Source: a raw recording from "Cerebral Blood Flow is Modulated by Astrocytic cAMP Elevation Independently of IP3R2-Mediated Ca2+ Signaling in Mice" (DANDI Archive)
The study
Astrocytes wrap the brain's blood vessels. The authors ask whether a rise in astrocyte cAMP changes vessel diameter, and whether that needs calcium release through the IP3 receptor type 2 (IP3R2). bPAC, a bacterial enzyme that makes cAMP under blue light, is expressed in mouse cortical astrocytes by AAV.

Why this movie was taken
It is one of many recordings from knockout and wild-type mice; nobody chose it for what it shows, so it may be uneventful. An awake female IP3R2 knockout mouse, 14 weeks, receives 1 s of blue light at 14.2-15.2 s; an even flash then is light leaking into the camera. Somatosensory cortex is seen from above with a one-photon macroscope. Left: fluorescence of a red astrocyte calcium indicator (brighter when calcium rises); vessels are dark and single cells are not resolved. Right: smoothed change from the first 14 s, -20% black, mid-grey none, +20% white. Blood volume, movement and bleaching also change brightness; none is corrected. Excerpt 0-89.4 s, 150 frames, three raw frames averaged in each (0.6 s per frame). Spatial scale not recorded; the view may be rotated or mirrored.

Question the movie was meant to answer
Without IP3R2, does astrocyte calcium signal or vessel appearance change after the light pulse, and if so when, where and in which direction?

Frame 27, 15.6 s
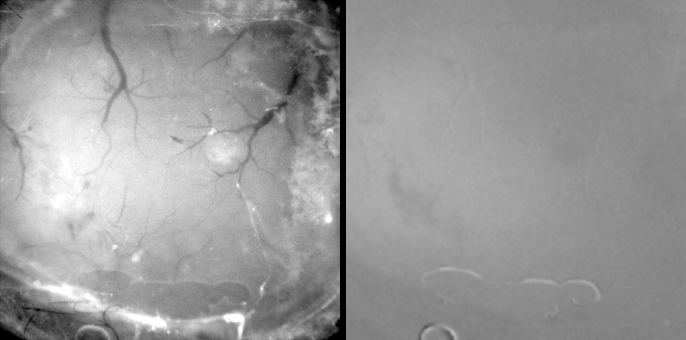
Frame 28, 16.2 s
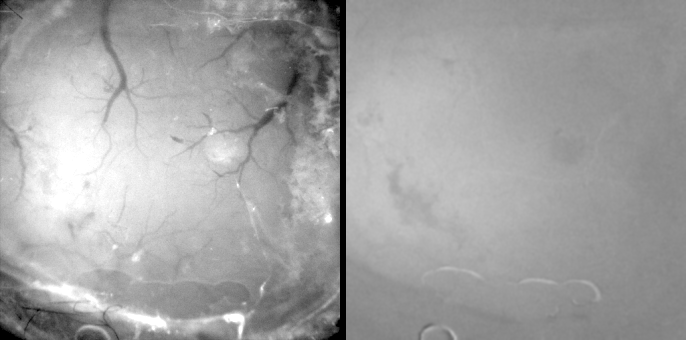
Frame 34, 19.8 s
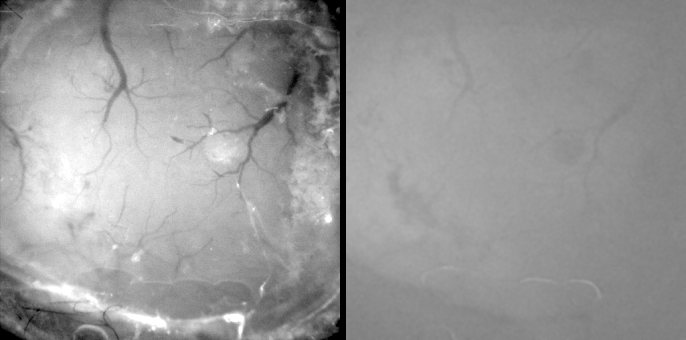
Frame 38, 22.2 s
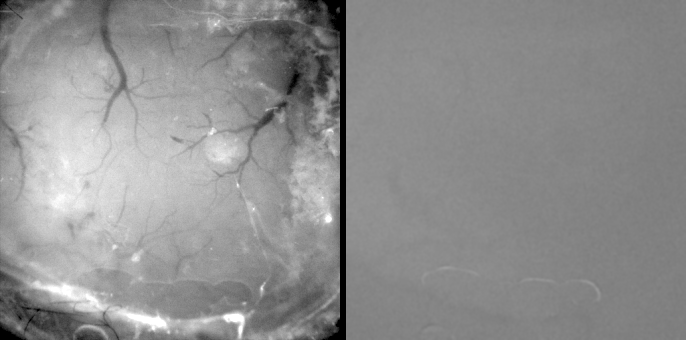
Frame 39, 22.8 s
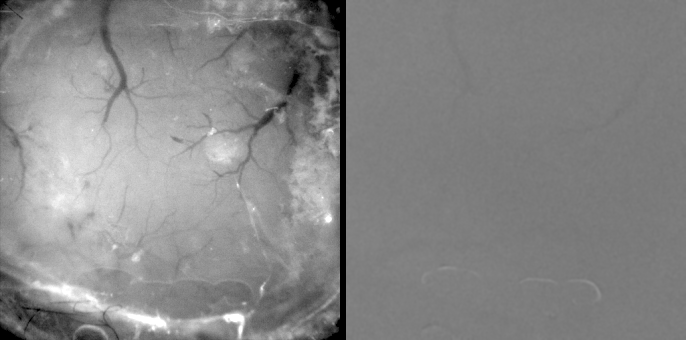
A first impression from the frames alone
A broad astrocyte-indicator rise keeps climbing after the light has ended, in a mouse without IP3R2. Seen: about 6% excess at 15.6 s, about 9% at 16.2 s, a peak of about 11% near 17 s in the brightest cortex, then return to baseline by about 22.8 s. It has no travelling front and no second rise. Leak cannot grow in the dark. Established: IP3R2 is the main store-release route in astrocytes, so calcium would need another route such as plasma-membrane entry or other stores. Inference: bPAC cAMP may drive that route everywhere at once, which would explain the lack of spread. A fast indicator effect of blue light could be added to a slower calcium component. Companion recordings reportedly show the same event at 3-4%, so it is tied to the light, but this mouse's larger size is unexplained. bPAC, arousal and indicator photophysics are not separated.

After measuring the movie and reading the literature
Astrocyte glow keeps rising after blue light ends
In mice lacking the main astrocyte calcium-release channel, the red calcium-indicator glow of the cortex kept climbing for one to four seconds after a 1 s blue flash ended (4 of 4 flash recordings, 3 mice) and faded within several seconds, but no recording without the light-driven cAMP enzyme was available, so the cause is untested.

No bPAC-free or eye-shielded recording was available, so cause is untested; what follows separates what is seen from what is guessed.

Seen. After a 1 s blue flash, the red astrocyte calcium indicator in this knockout mouse goes on brightening in the dark. The most responsive tenth of cortex is 6.6% above baseline in the first dark frame, 12.1% 1.2 s later and near zero by 22.2 s. The left panel, analysed separately, agrees. In tiles chosen from the decay phase, growth after light-off is 5.3%; none of 109 overlapping windows elsewhere in the recording climbs more than 2.8%. Nearly all strong tiles peak within 0.6 s of one another. The response is strongest at the left and lower left, not specially at the forked vessel.

Growth in the dark exceeds each recording's own noise in 4 of 4 knockout recordings from three mice, though only just in the second recording of this mouse. In the single wild type it does not. That result speaks against a general claim. The startle session of the same mouse, without blue light, stays within about 1%.

Artefacts. In the main movie the cortex hardly shifts and the response is the inverse of the leak; two companions show a weak positive relation of the first dark frame to the leak. Frame averaging cannot spread the flash into the first dark frame, but it hides events faster than 0.6 s. Vessels darken slightly as tissue brightens, so constriction is not the cause.

Guessed. Red indicators of the mApple family brighten under blue light, and R-GECO1 relaxes with a half-life below 1 s. Half-falls of 1.8-3.6 s and varied peak times make photophysics alone unlikely in the knockouts, but the first dark frame holds up to half of the peak and may include it. The indicator is not named in the record. The animal seeing the flash is the strongest rival: light in the brain can drive the retina, and startle times are missing. Astrocytes without IP3R2 keep some calcium signalling, so a cAMP-driven route is possible; I give it about 40%.

The wild type alone keeps a raised signal at 27.6-37.8 s. With one such animal, that is only a lead.

Nearest known work is R-GECO1 photoactivation; only the growth after light-off is left over. The source paper could not be reached and probably plots the average of this experiment (inferred). The observation is confirmed; its reading as cAMP-driven calcium is partly supported. The same flash in knockouts with indicator but no bPAC, eyes shielded, would decide it.

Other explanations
1. Arousal or seeing the flash, about 28%. For: awake mice, jittered peak 2-5 s after flash onset; 473 nm light in the brain evokes visual cortex responses in opsin-free mice. Against: same mouse's startle session never exceeds about 1%, but startle times are not stored, so it may hold no strong arousal.
2. Indicator photophysics alone, about 18%. For: mApple-based indicators photoswitch under blue light; large first dark frame with the same map; the WT has no significant growth. Against: growth in the dark in 4 of 4 KO recordings with variable peaks. Slow recovery from a dark state under continuous 560 nm light, or pH, is not excluded.
3. Blood volume or photodilation, about 6%. Light alone dilates arterioles, which should darken the image; in the main movie vessels fell 0.5-1.0% relative to surrounds while tissue rose 12%. In the other movies the vessel measure shows no consistent sign.
4. Movement, leak or camera lag, about 3% for the main movie. Image shift and leak map argue against. Against me: the leak map is not negative everywhere (first dark frame against leak, r = +0.33 in 16130113 and +0.39 in 16130109), rims at the bottom of the main view move, and the WT shifts 1-1.5 px.
5. Direct effect of cAMP or light on the indicator or cell volume, about 5%: untestable here.

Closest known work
Nearest: PMC3586699 (opened). R-GECO1 is photoactivated by blue light, half-life 0.56-0.94 s. Same: a red indicator brightens with blue light. Differs: it decays from light-off; here the KO signal grows in the dark. What is left as new is only that growth, seen in 4 KO recordings.
PMC13167472 (opened): jRGECO1a and RCaMP3 photoswitch under 470 nm, RCaMP3 then decays. Same caveat.
PMC12293227 (opened): small sporadic IP3R2-independent astrocyte transients persist in knockouts. Same: calcium without IP3R2. Differs: not light- or cAMP-triggered, not synchronous.
PMC12554215 (opened): red-light cyclase DdPAC in cortical astrocytes; plasticity persists without IP3R2, blood signals rise. Differs: different cyclase; no in vivo astrocyte calcium trace in the passages read.
PMC10487464 (opened): 1 s blue light on astrocyte Opto-alpha1AR gives about 30 s of calcium. Differs: Gq route, IP3R2 present.
PMC5290324 (opened): light alone dilates arterioles, astrocyte calcium not raised (-4%). Differs: no bPAC, green indicator.
PMC11543908 (opened): off-target visual responses to brain light.
PMC5544736 (opened): bPAC cAMP read with a red cAMP sensor in HeLa cells.
PMC13355343 (opened): astrocyte calcium-cAMP crosstalk, mainly calcium driving cAMP.
PMC5471599 (not opened, listed): abstract says PKA potentiates IP3R1 and IP3R2.

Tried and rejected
Leak or lag: map opposite to leak in the main movie, though not in every companion. Image shift: none of note in the main movie; 1-1.5 px in the WT. Saturation: dropped. Whole-field flicker: removed by tile difference.
Processing: the light ended at 15.2 s and the first frame used spans 15.6-16.2 s, so averaging three raw frames cannot carry leak into it; the left panel, which is not the smoothed change, shows the same rise. Averaging does hide anything faster than 0.6 s, including a fast front and fast photoswitching. The excerpt supplies only 14 s of baseline and shows one flash. Uncorrected drift affects the late level, not a 1.2 s rise.
Dropped: my earlier wording that the late-peaking bump repeats in all four companions; the wild type's growth is within noise.

